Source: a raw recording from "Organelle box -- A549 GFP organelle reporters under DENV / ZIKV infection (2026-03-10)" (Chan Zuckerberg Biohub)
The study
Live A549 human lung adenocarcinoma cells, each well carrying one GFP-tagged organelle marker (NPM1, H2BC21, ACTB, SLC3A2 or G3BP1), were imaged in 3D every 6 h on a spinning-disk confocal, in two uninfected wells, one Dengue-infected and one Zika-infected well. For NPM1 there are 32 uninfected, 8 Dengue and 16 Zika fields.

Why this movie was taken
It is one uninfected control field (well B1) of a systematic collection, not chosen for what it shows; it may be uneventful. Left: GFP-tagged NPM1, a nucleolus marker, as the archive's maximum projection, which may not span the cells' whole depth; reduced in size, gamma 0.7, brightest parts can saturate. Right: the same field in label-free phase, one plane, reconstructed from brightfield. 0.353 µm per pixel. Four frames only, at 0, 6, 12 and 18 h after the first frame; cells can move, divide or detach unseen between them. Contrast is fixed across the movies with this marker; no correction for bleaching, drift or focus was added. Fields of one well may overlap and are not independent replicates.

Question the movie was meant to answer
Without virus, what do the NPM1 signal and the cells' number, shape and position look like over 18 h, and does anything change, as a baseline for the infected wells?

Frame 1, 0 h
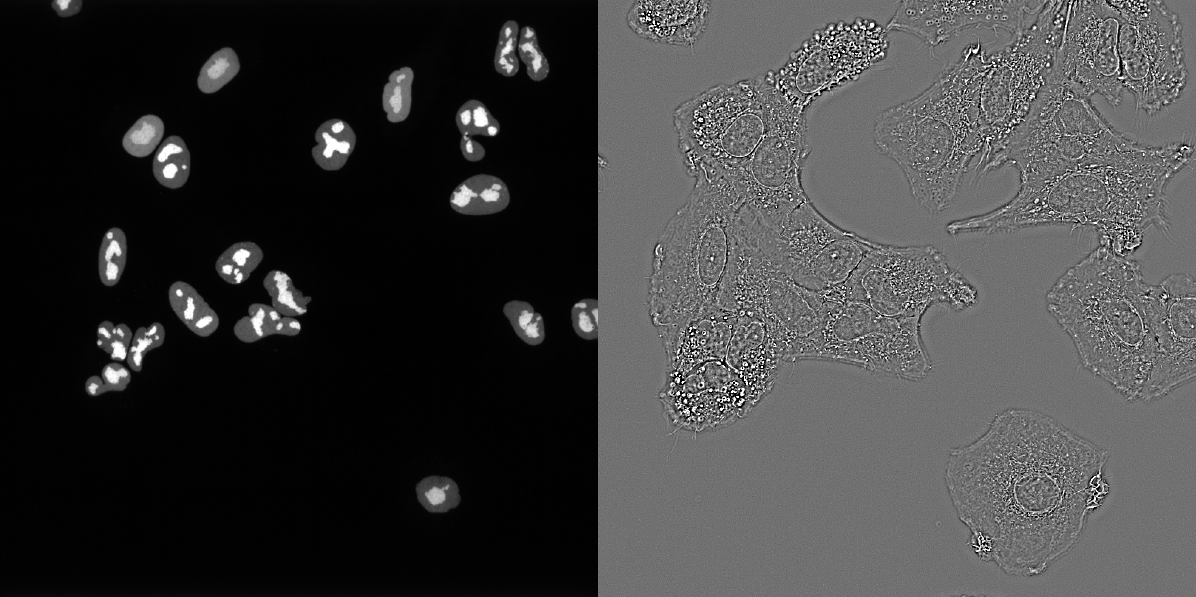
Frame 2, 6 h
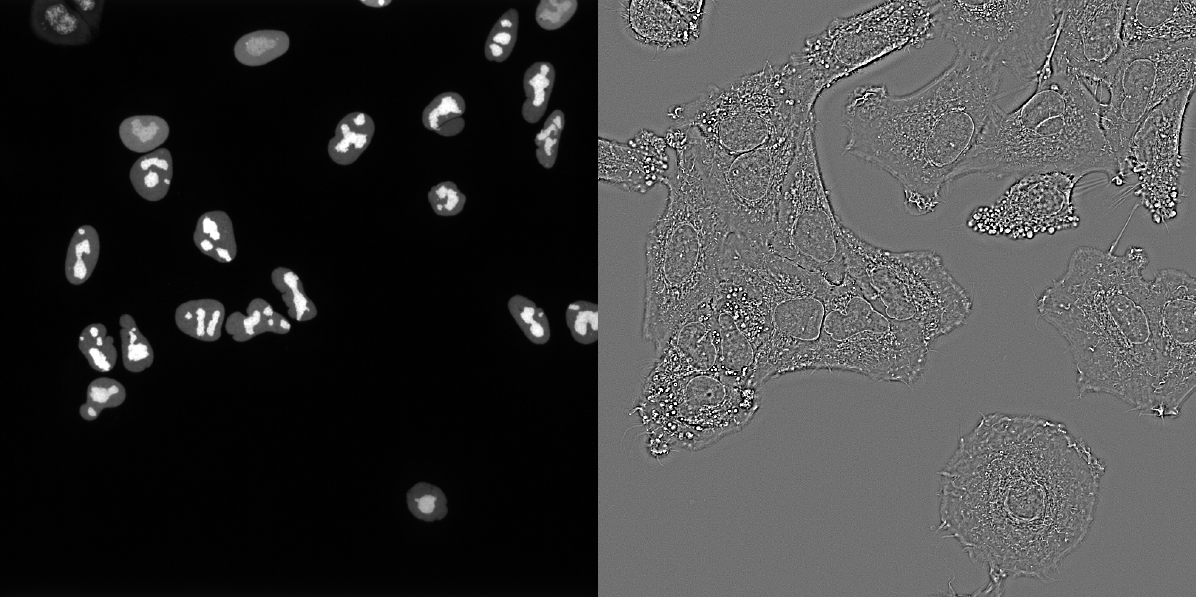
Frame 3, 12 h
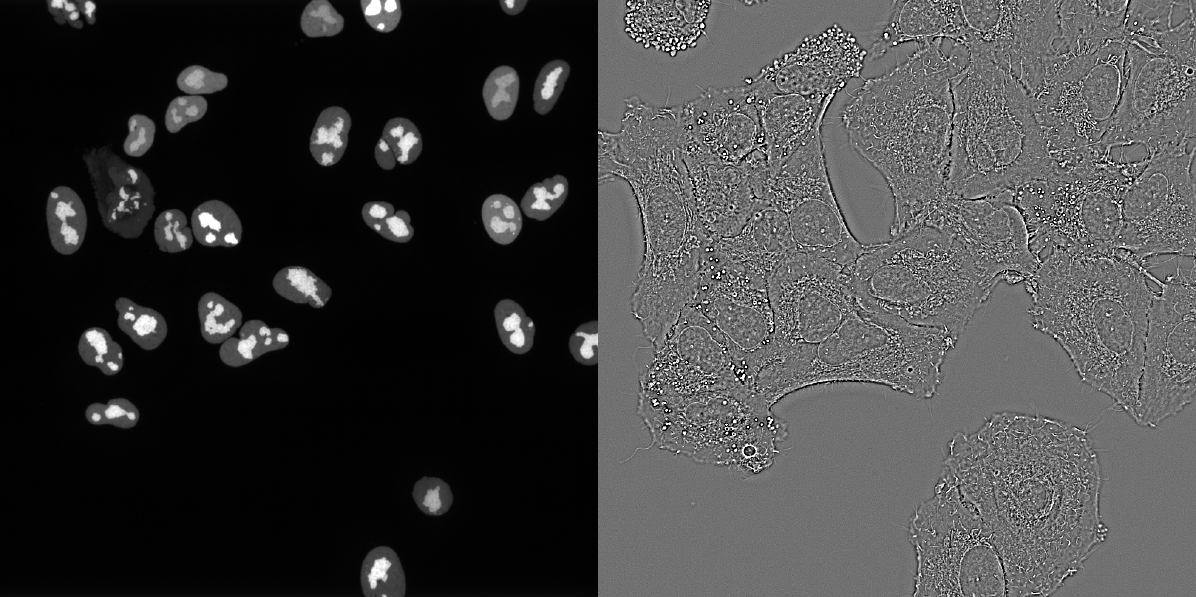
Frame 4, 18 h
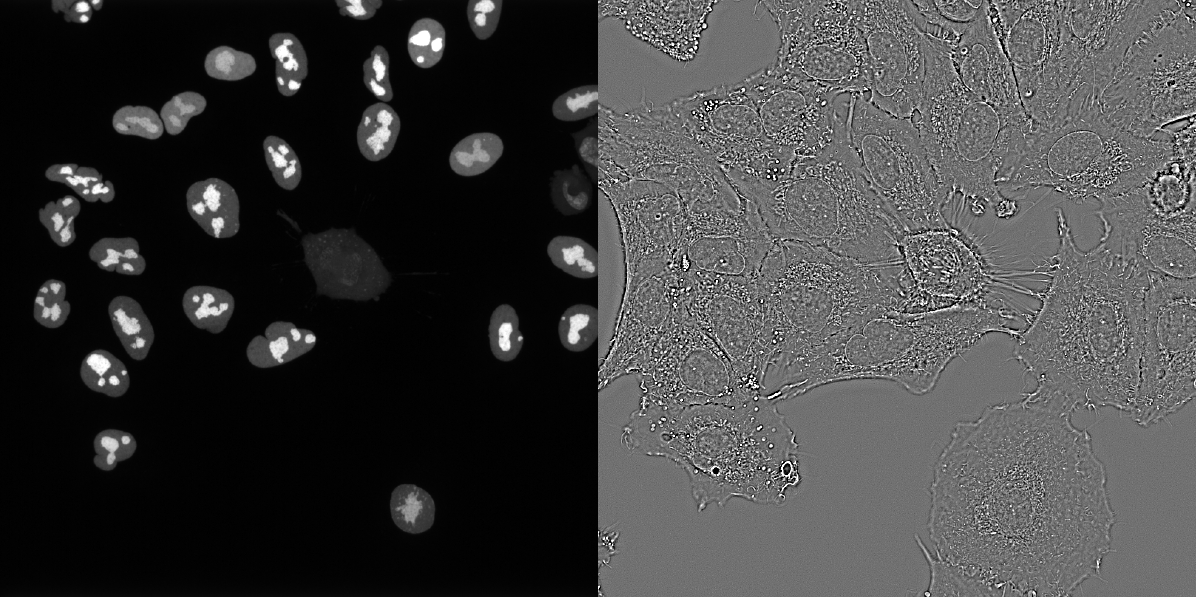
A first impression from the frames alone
NPM1 fills a still-spread cell while coarse nucleolar fragments remain. Seen: at 12 h one cell has faint NPM1 throughout its cytoplasm, and several angular, bright nucleolar pieces persist with no clear nuclear outline. The cell is still elongated with a ragged trailing edge, not rounded. Its best-placed predecessor is the nucleus with large nucleoli that touched a weak nucleus at 0 and 6 h and has no other obvious match at 12 h. Known: rounding, nucleolar disassembly and envelope opening normally come close together at mitotic entry. Inference: this is either a brief prometaphase stage in which nuclear and cytoplasmic pools mix before the granular component has dissolved, or an interphase envelope rupture. The two differ in meaning: rupture in an uninfected cell would imitate a virus-like NPM1 leak.

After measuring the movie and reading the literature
Nucleolar pieces remain in an NPM1-filled cell
In 1 of 19 cells or cell groups with the nucleolar protein NPM1 outside the nucleus, large nucleolar pieces remained in a still-flat uninfected lung cancer cell, most likely caught just as its nucleus opened for division, although a burst nucleus cannot be ruled out.

What would decide this case is missing. There is no DNA, lamin or NLS signal, no z-stack, and no frame within 6 h. The one fate test I could run leaned against a clean division. I therefore confirm the picture and leave its cause open.

Seen: NPM1 belongs inside a closed nucleus. In one uninfected cell at 12 h it fills about 530 µm² of a flat, tailed cell, while seven coarse pieces remain, unsaturated and holding 32% of the projected signal. Cytoplasm is 0.061, remaining lobes 0.081, intact neighbouring nucleoplasm 0.153. Mixing is nearly complete.

Counted: in 24 frames of six movies, 90 regions were flagged, and by eye 19 are cells or cell groups with cytoplasmic NPM1. Only this one has coarse angular pieces (1 of 19). The others are mainly rounded or dividing cells and cells with fine granular nuclei. This fits a stage of minutes, or a rare accident.

Inferred: I favour mitotic entry around envelope breakdown, about 55%. The diffuse level matches most rounded and anaphase cells (32-39 against 34-37) and exceeds cells with re-formed nuclei (17-28), but full mixing by rupture could look the same. The nucleolar pieces are smaller than in neighbours. The nearest paper opened, PMC8823707, finds in DT40 cells that nuclear proteins leak before the lamina is gone and that nucleolar proteins loosen from chromatin before the nucleolus visibly changes.

Against this reading: no condensed chromosomes are visible; the dark gaps may be organelles; the cell is spread; the lobes stay 1.3 times brighter than the cytoplasm; the lower lobes have a phase rim better than all 40 shifted controls, although the whole contour ranks only 4/40 and one control nucleus failed. The two lobed nuclei proposed as products have projected totals of 532 and 362, ratio 1.47, against 0.89-1.07 in four apparent sister pairs. The predecessor is also contested. A wide rupture of a lobed nucleus therefore keeps about 32%.

Could the data handling have made it? The archive's maximum projection can stack structures from different depths and may miss part of the cell, so piece shapes, lobe brightness and totals are unreliable. It can hardly create NPM1 across a whole cell whose edge follows its phase outline. The 6 h excerpting, not the pixels, is what hides the cause.

As new there remains one snapshot of a known kind of event. For the infected wells it is a caution: one cell with NPM1 outside the nucleus need not be a viral effect.

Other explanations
Large rupture of a lobed interphase or early-G1 nucleus, about 32%. For: spread shape, brighter lobes, partial rim, possible single multi-lobed successor at (82,181). Against: near-complete mixing, broken nucleoli, no second example among 19. Abnormal mitotic exit or slippage, about 8%: other cells with re-forming nuclei show fine granules; the measured examples hold 0-9% of signal above grey 130 against 32%, though one with a compact nucleus and blebbing cytoplasm in other3 frame 1 has 112 px above 130 in 4 parts. Dying cell, about 3%: ordinary phase texture and retained pool speak against it. Overlap or display artefact, about 2%: the outline follows the phase cell edge, but a maximum projection can superpose structures at different depths.

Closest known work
Nearest opened: PMC8823707 (passages). Synchronised chicken DT40 cells lose nuclear barrier function early in prophase, with 3xGFP-NLS leakage while lamina is largely continuous; NPM1-class proteins leave chromatin before nucleolar morphology changes. Same: mixing can precede visible nucleolar loss. Differs: species, synchronisation, and I found no NPM1-GFP image of this state in the passages. Left as new: one A549 snapshot of coarse NPM1 pieces in an NPM1-filled, unrounded cell. Also opened at passages: PMC9151767, nucleolus disassembles along with envelope breakdown; PMC4032110, B23 and others go to the chromosome periphery; PMC7397901, early and late recruitment to mitotic chromosomes, fixed cells; PMC10933478, U2OS ruptures seen as GFP-Nuc loss and recovery, no nucleolar readout in passages; PMC13761373 (abstract passage only), blebs form within 12 h of mitotic exit and rupture. Not opened: PMC5778756 (abstract), human flat mitotic cells. From memory, a lead only: Leung et al. 2004 on live nucleolar breakdown; not returned.

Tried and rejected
Lineage by position and nucleolar pattern: (65,219) and (215,224) trace back well, the target does not. Fate by projected total: leans against equal division, not accepted as proof because maximum projection does not conserve signal and cells enter at the left edge; measured mitotic or post-mitotic cells project 149-253 against 385 for the target. Phase rim as proof of rupture: mixed results, several contours tried, a control failed. Dark gaps as chromosomes: left strip overlies granular phase, and the upper gap overlies dark granules, so either may be organelles. First census filter could miss cells merged with bright nuclei; replaced by a check, which recovers the target and the known anaphase cells. Saturation and panel misalignment: none and about 1 px.

